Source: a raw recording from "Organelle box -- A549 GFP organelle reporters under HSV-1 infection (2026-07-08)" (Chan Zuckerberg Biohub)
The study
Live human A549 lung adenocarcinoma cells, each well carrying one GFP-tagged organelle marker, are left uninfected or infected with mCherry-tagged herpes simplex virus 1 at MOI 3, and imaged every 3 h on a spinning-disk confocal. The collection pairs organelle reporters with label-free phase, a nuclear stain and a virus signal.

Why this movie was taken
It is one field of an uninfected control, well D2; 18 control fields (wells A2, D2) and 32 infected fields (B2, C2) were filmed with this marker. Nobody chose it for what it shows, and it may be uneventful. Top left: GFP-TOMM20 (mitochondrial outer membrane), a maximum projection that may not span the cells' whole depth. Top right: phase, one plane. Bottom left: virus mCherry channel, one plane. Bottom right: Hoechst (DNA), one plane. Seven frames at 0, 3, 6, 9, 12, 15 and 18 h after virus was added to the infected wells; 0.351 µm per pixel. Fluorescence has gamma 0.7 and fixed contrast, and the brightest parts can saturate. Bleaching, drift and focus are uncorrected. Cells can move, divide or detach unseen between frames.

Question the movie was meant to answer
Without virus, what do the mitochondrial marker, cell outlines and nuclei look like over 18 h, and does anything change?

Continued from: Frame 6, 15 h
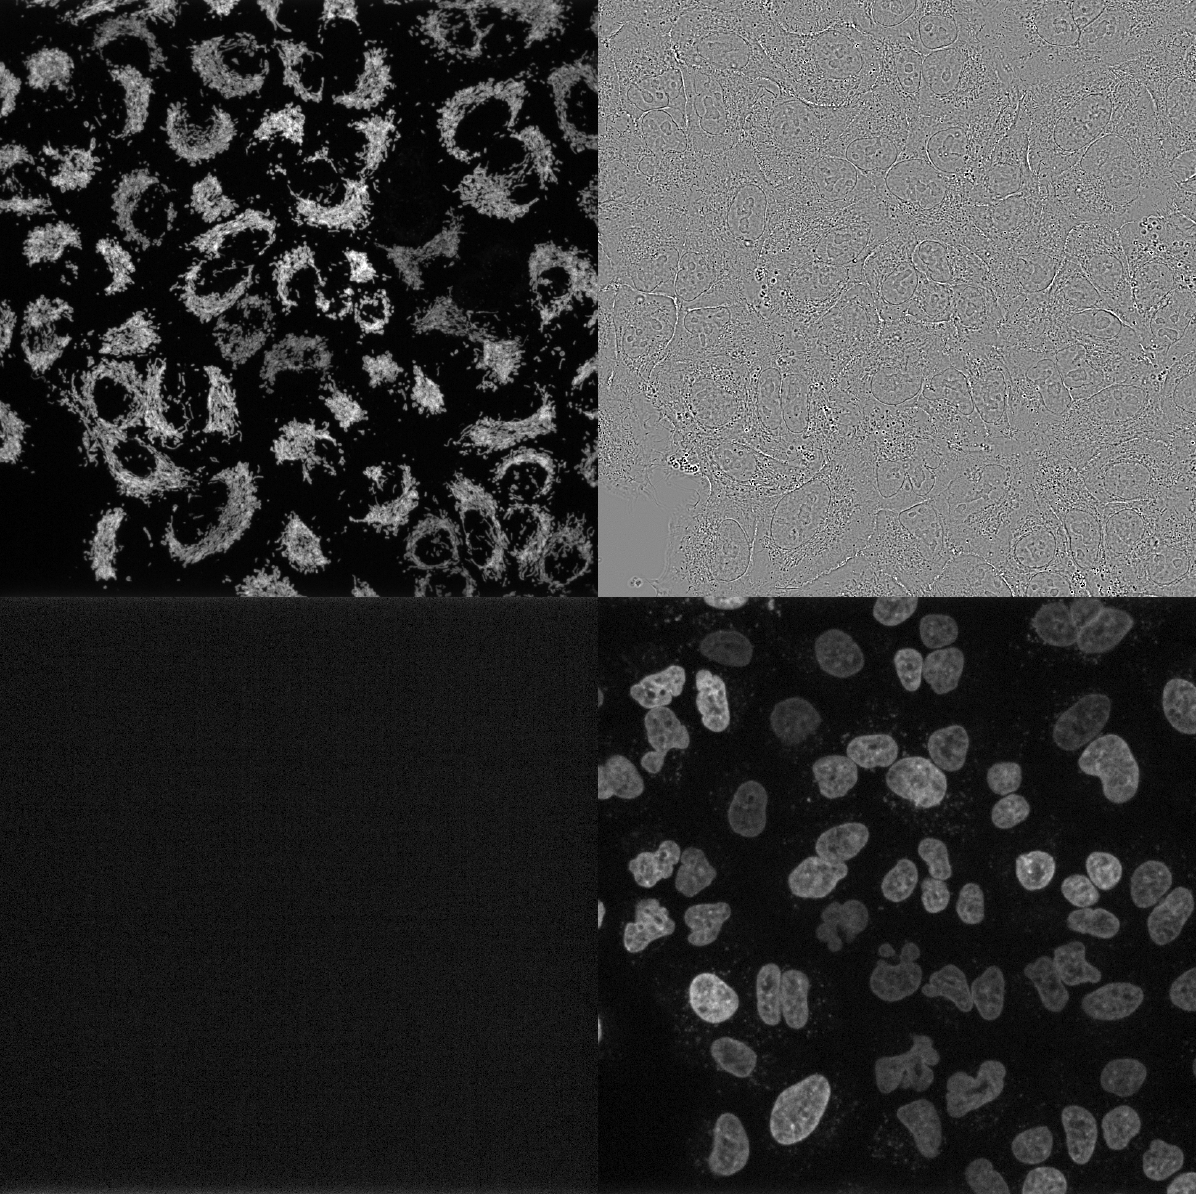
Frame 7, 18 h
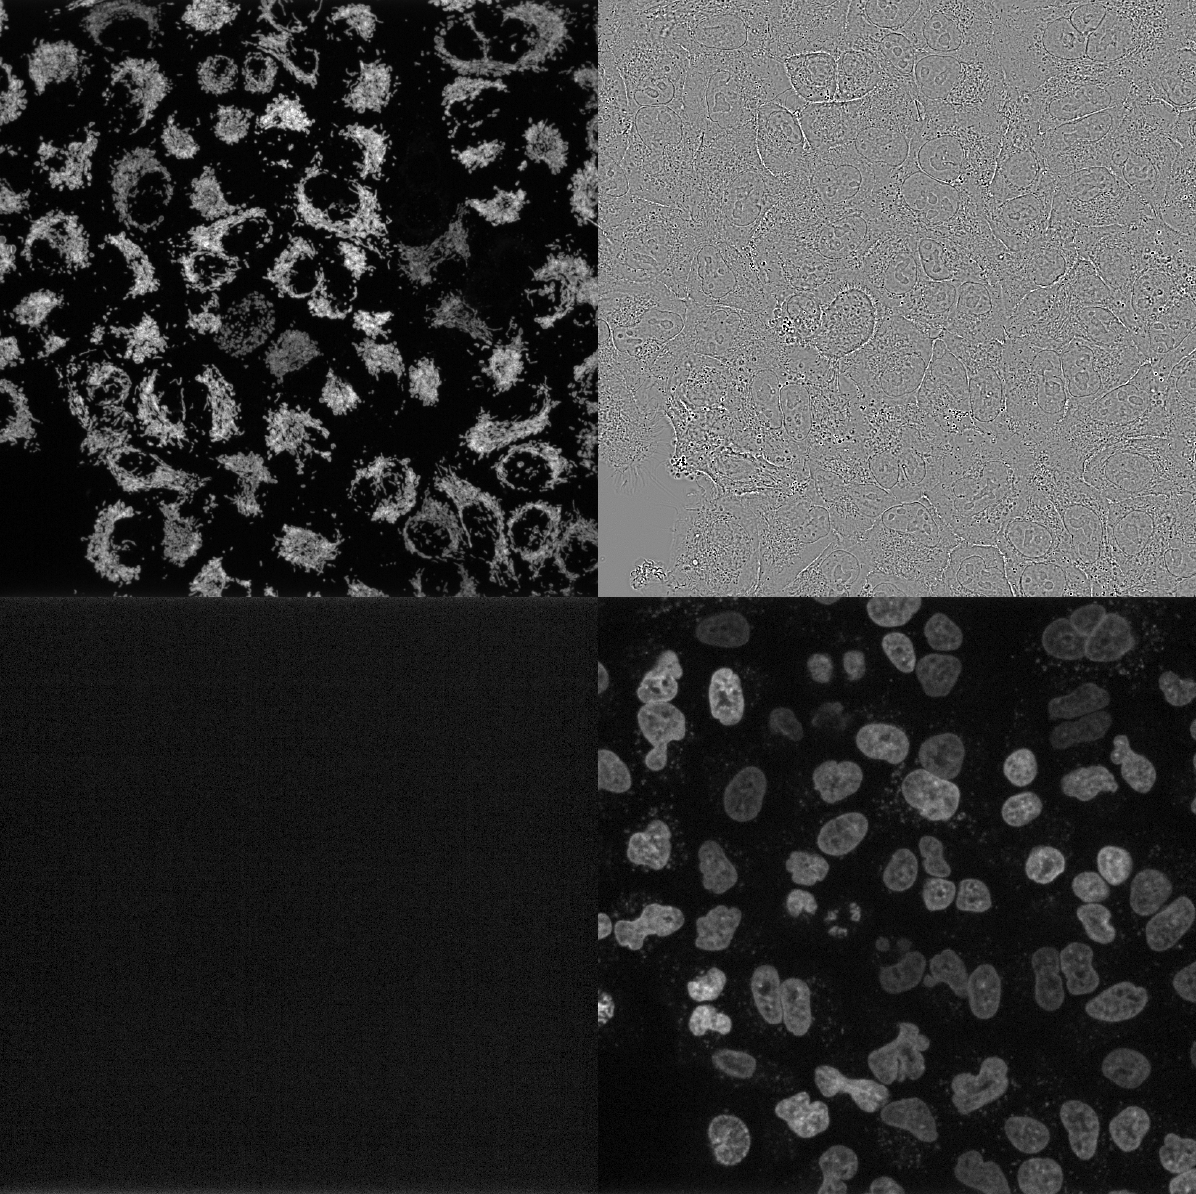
Division surges again: about seven interphase cells at 15 h are each replaced by two nuclei. In the upper centre, one pair is just finishing cytokinesis, two rounded daughters pressed together with mitochondria ringing each small nucleus. Beside the lower-left gap, a large smooth oval nucleus has given way to a dumbbell-shaped and a lobed nucleus, and its mitochondrial crescent to two clusters. Lobing can therefore probably arise during mitosis or nuclear reassembly, perhaps from missegregation.

Near the centre, a dim, deeply lobed cell has rounded up. Its DNA forms scattered condensed clumps and its mitochondria are dispersed fragments, favouring prometaphase or an abnormal mitosis over apoptosis; this single DNA plane cannot settle which.

Interphase cells have not fragmented with it. Their mitochondria remain rods and short tubules; some, including those of the elongated sister pair, look slightly shorter or thicker than 3 h earlier, but the difference is much smaller than in the rounded cell. Crowding, light exposure, medium ageing or focus could each produce so slight a shift. The remaining lower-left gap has hardly narrowed. Without virus, growth, division and nuclear irregularity continue; the virus channel stays empty.

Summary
Uninfected A549 cells coordinate mitochondrial organisation with growth, spreading and division. In interphase, TOMM20 outlines rods and tubules packed around or beside the nucleus, positions that in other cells depend largely on microtubules. Cells entering mitosis draw in or round up and condense their chromosomes, but mitochondrial form then varies: a tubular network or ring at 0 and 3 h, short curved tubules at 6 h, and at 9 h scattered pieces in one metaphase cell but long tubules in an anaphase cell. Both daughters receive mitochondria, which gather into dense clusters and then open out, as at 12–15 h.

Divisions, seen or inferred, occur in every interval, with three cells caught in mitosis at 9 h, at least three more probably completed unseen between 6 and 9 h, and about seven probable divisions between 15 and 18 h. Most condensed figures become paired interphase nuclei within 3 h. A rough count rises from just under 50 nuclei at 0 h to about 75 at 18 h, although cells entering the field contribute. Bare substrate shrinks from roughly 18% of the field to 2–3% by 12 h, then hardly changes, leaving a remnant at the lower left. Irregular nuclei persist, and some of the cells carrying them divide.

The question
The movie largely answers the question. Without virus, cells keep dividing and crowding, interphase mitochondria remain rods and tubules to 18 h, and the virus channel stays at background in every frame, whereas in an infected field it begins to rise at 6 h and is strong from 9 h. Lobed nuclei are present from 0 h, so they cannot by themselves indicate infection. Small mitochondrial pieces in a rounded cell can also be mitotic.

What changes besides cell number is gradual. Mitochondria become very slightly less filamentous toward 18 h, without a step at the end, and three other uninfected fields from both wells drift similarly. Crowding, light exposure, medium ageing or focus could contribute, and the movie cannot separate them. Nuclear Hoechst signal also dims, which could be bleaching, dye dilution at division or focus. Sampling every 3 h cannot measure mitotic timing.

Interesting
1. The almost unlabelled cells divide, and their daughters stay nearly TOMM20-negative to 18 h. A heritable silenced or lost transgene is likely; absent mitochondria are unlikely. Confidence is high for persistence and moderate for cause. An independent mitochondrial stain and transgene PCR on sorted cells would test this.

2. A dim, multilobed cell keeps its lobes from 0 to 15 h, then rounds with scattered DNA clumps at 18 h. A cell with a cleft nucleus leaves two knobbly daughters at 15 h, and a smooth nucleus gives rise to two irregular ones at 18 h. Lobing is probably compatible with cycling and may be regenerated by faulty segregation. Confidence is moderate. Imaging H2B and lamin every few minutes in three dimensions would show whether lagging chromosomes precede lobing.

3. Faint Hoechst specks outside nuclei rise steadily from 0 h, from about 75 to 400 detected in this field, more than the growth in cell number explains. They rise about three- to fourfold in three other uninfected fields from both wells. They could be dye in lysosomes, mitochondrial nucleoids, debris or mycoplasma. Confidence is high for the rise and low for identity. LysoTracker, anti-DNA staining and mycoplasma PCR would distinguish these. Hoechst itself can slow proliferation at 57 nM in other cells (PMC11468280), so unstained and unimaged wells would test dye and light effects.

